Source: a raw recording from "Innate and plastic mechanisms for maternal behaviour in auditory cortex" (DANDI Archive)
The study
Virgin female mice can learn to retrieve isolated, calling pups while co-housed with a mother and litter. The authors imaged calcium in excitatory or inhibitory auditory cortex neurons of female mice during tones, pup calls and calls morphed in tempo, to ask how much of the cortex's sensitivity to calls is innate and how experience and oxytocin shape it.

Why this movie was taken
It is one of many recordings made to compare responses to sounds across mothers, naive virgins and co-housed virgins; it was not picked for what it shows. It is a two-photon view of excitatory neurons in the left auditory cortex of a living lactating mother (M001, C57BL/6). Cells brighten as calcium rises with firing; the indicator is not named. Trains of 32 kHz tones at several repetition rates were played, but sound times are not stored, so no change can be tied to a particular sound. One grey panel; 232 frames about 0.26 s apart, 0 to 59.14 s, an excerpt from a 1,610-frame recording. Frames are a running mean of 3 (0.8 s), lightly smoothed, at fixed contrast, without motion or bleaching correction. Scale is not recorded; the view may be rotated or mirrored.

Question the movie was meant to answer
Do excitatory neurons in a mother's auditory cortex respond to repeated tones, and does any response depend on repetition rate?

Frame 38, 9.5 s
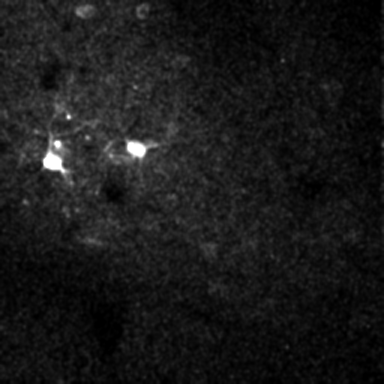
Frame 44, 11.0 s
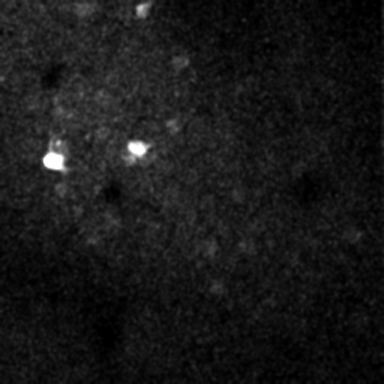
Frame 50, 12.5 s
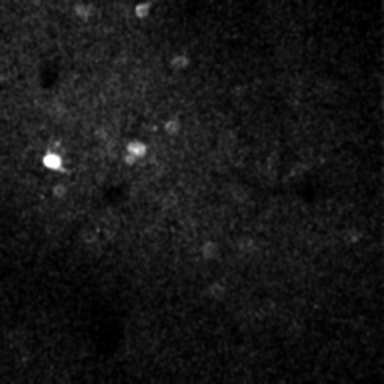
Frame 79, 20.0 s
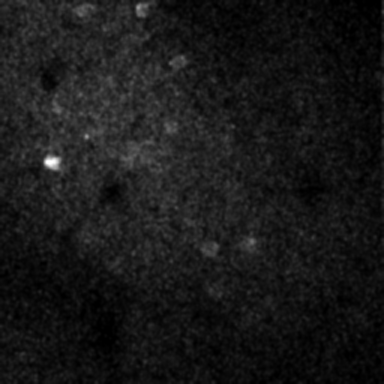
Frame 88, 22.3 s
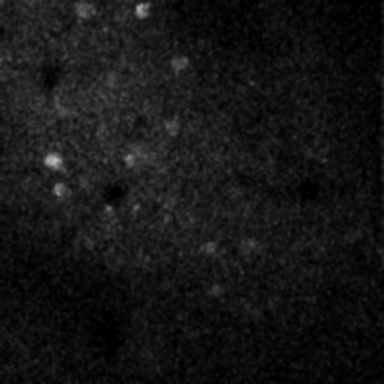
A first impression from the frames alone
A third, distant structure lights up with both strong joint bursts of the large pair. A compact, slightly elongated patch brightens at 9.5 to 10.0 s and in about the same place at 33.0 to 33.8 s, when both large neurons are strongly active. It is not evident at 8.2 to 8.4 s or 31.2 to 32.0 s, and not clear during the weaker or single-cell bursts near 47 and 57 s. The notes do not mention it. The 33 s appearance falls outside a shared event, so mesh recruitment alone does not explain it. It may be a third neuron sharing the pair's drive, or a dendrite of a large cell re-entering the plane. Either would extend the coactive group beyond two somata. A faint point near the same place at 21.8 s is a possible exception.

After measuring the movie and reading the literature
Faint third spot joins two big neurons' bursts
A small faint spot in a mother mouse's auditory cortex lit up in two strong joint bursts of two large neurons, but it joined the first about a second late and stayed dark in their other bursts, so it is probably a separate cell or process that is sometimes active with them.

The first reader saw a compact patch, well away from two large neurons, brighten with both of their strong joint bursts. That is correct. It lies at the same point within about 1 px both times, and in this 59 s clip its signal passes 4 SD in two episodes only, at 9.2-10.5 and 33.0-34.6 s. Registration did not create it.

What it is cannot be settled here. There is no z-stack, no visible connection, no sound timing and only 232 of 1,610 frames. The evidence is two events in one animal.

Counted by event, the patch joins 2 of 2 strong joint bursts with a visible onset, but 2 of 5 left-cell and 2 of 4 right-cell bursts, and 1 of 6 mesh events. In burst 1 both somata rise most steeply at 7.9 s and the patch at about 9.0 s; in burst 2 all three rise within a frame. The patch is stronger in burst 2 although the right cell is weaker. Outside the bursts its correlation with the right cell is 0.02 and with the left 0.33. It is therefore not a simple readout of the pair.

The display averages three frames. This blurs onsets by about one frame but cannot make a four-frame lag, and noise resampling keeps the patch's half-rise at 9.2-9.5 s. Contrast clipping flattens both somata in burst 1, so amplitude comparisons for the left cell are weak; for the right cell clipping works against the reversal I report. The excerpt decides how few events there are.

A punctum at (69,116) shares the patch's timing in both bursts, but also fires alone at 31.7 s. Thirteen of 22 active sites within 100 px start late in burst 1; only 3 return in burst 2, the patch and two sites above the left cell. This raises the dendrite reading to about 0.3, although dendrites near the somata rise on time and no process reaches the patch. I still favour a separate weak cell or neurite, at about 0.5.

Third sites of this kind are common: 17 of 23 coactive pairs in three other movies have one, where time-shifted traces give 0.27 to 0.50 by movie; with a weaker third site required, 11 of 23. Correlated, spatially compact groups in auditory cortex are in print (PMC6968873), as are dendrites that miss somatic events (PMC6974354). The source paper could not be opened. The sighting is sound; its cause is untested, and the kind of event is ordinary.

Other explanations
1) Dendrite of a large cell, filling only in the strongest bursts: about 0.3. For: 2 of 2 strong joint bursts; 13 of 22 active sites within 100 px start late in burst 1, and the 3 that return in burst 2 are the patch and two sites above the left cell, (57,107) and (68,116); distal dendrites can miss somatic events (PMC6974354). Against: dendrites near both somata rise at 8.0-8.2 s; no process reaches the patch in difference or correlation maps; (68,116) fires at 31.7 s without the left soma; no patch signal in the left burst at 56.6 s. That last comparison is weak because the left soma is clipped in both (39% and 59% of pixels). 
2) Mesh or tone-linked recruitment as the sole cause: about 0.1. For: burst 1 onset matches the 9.1 s mesh rise. Against: 1 of 6 mesh events, and burst 2 falls between mesh peaks. 
3) Movement or scattered light: about 0.05. Against: registered shifts at both bursts are under 1 px, and the signal is unchanged without registration; landmarks show no consistent common change. For: my structural-similarity score rises in both bursts, so small axial motion is not excluded. 
The remaining 0.05 is unassigned.

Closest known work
Nearest opened: PMC6968873 (passages), cells with correlated spontaneous activity in mouse auditory cortex forming spatially compact groups. Same: partial co-activity of nearby elements in this area. Differs: identified cells and networks over weeks. What is left as new is only this individual faint spot. 
PMC6974354 (passages): V1 layer 5; almost all tuft events appear in the soma, about 40% of somatic events attenuate before the tuft. Same if the patch is a dendrite; differs in traced cells, layer and area. 
PMC6821494 (passages): most dendritic events in motor cortex coincide with global events. Differs: identified dendrites, task. 
PMC7459331 (passages): sparse bursting auditory cortex neurons after training. Resembles the pair, not the patch. 
PMC5504123 and PMC3693071 (search openings only): calcium in basal dendrites and burst-driven dendritic spikes.

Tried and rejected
Random-region null: the patch exceeds all 325, but it was picked for coincidence and most regions are empty. Circular shift p 0.005 is the smallest value that test could give and rests on two events. The base rate of third sites looked high, but its own shift null showed that part of it comes from choosing the best of many sites, so I claim less from it. Half-maximum onset of the punctum in burst 2 was invalid because it was already active; steepest rise and lag replaced it. One run crashed and was redone. My similarity score tracks brightness and failed as a focus test.

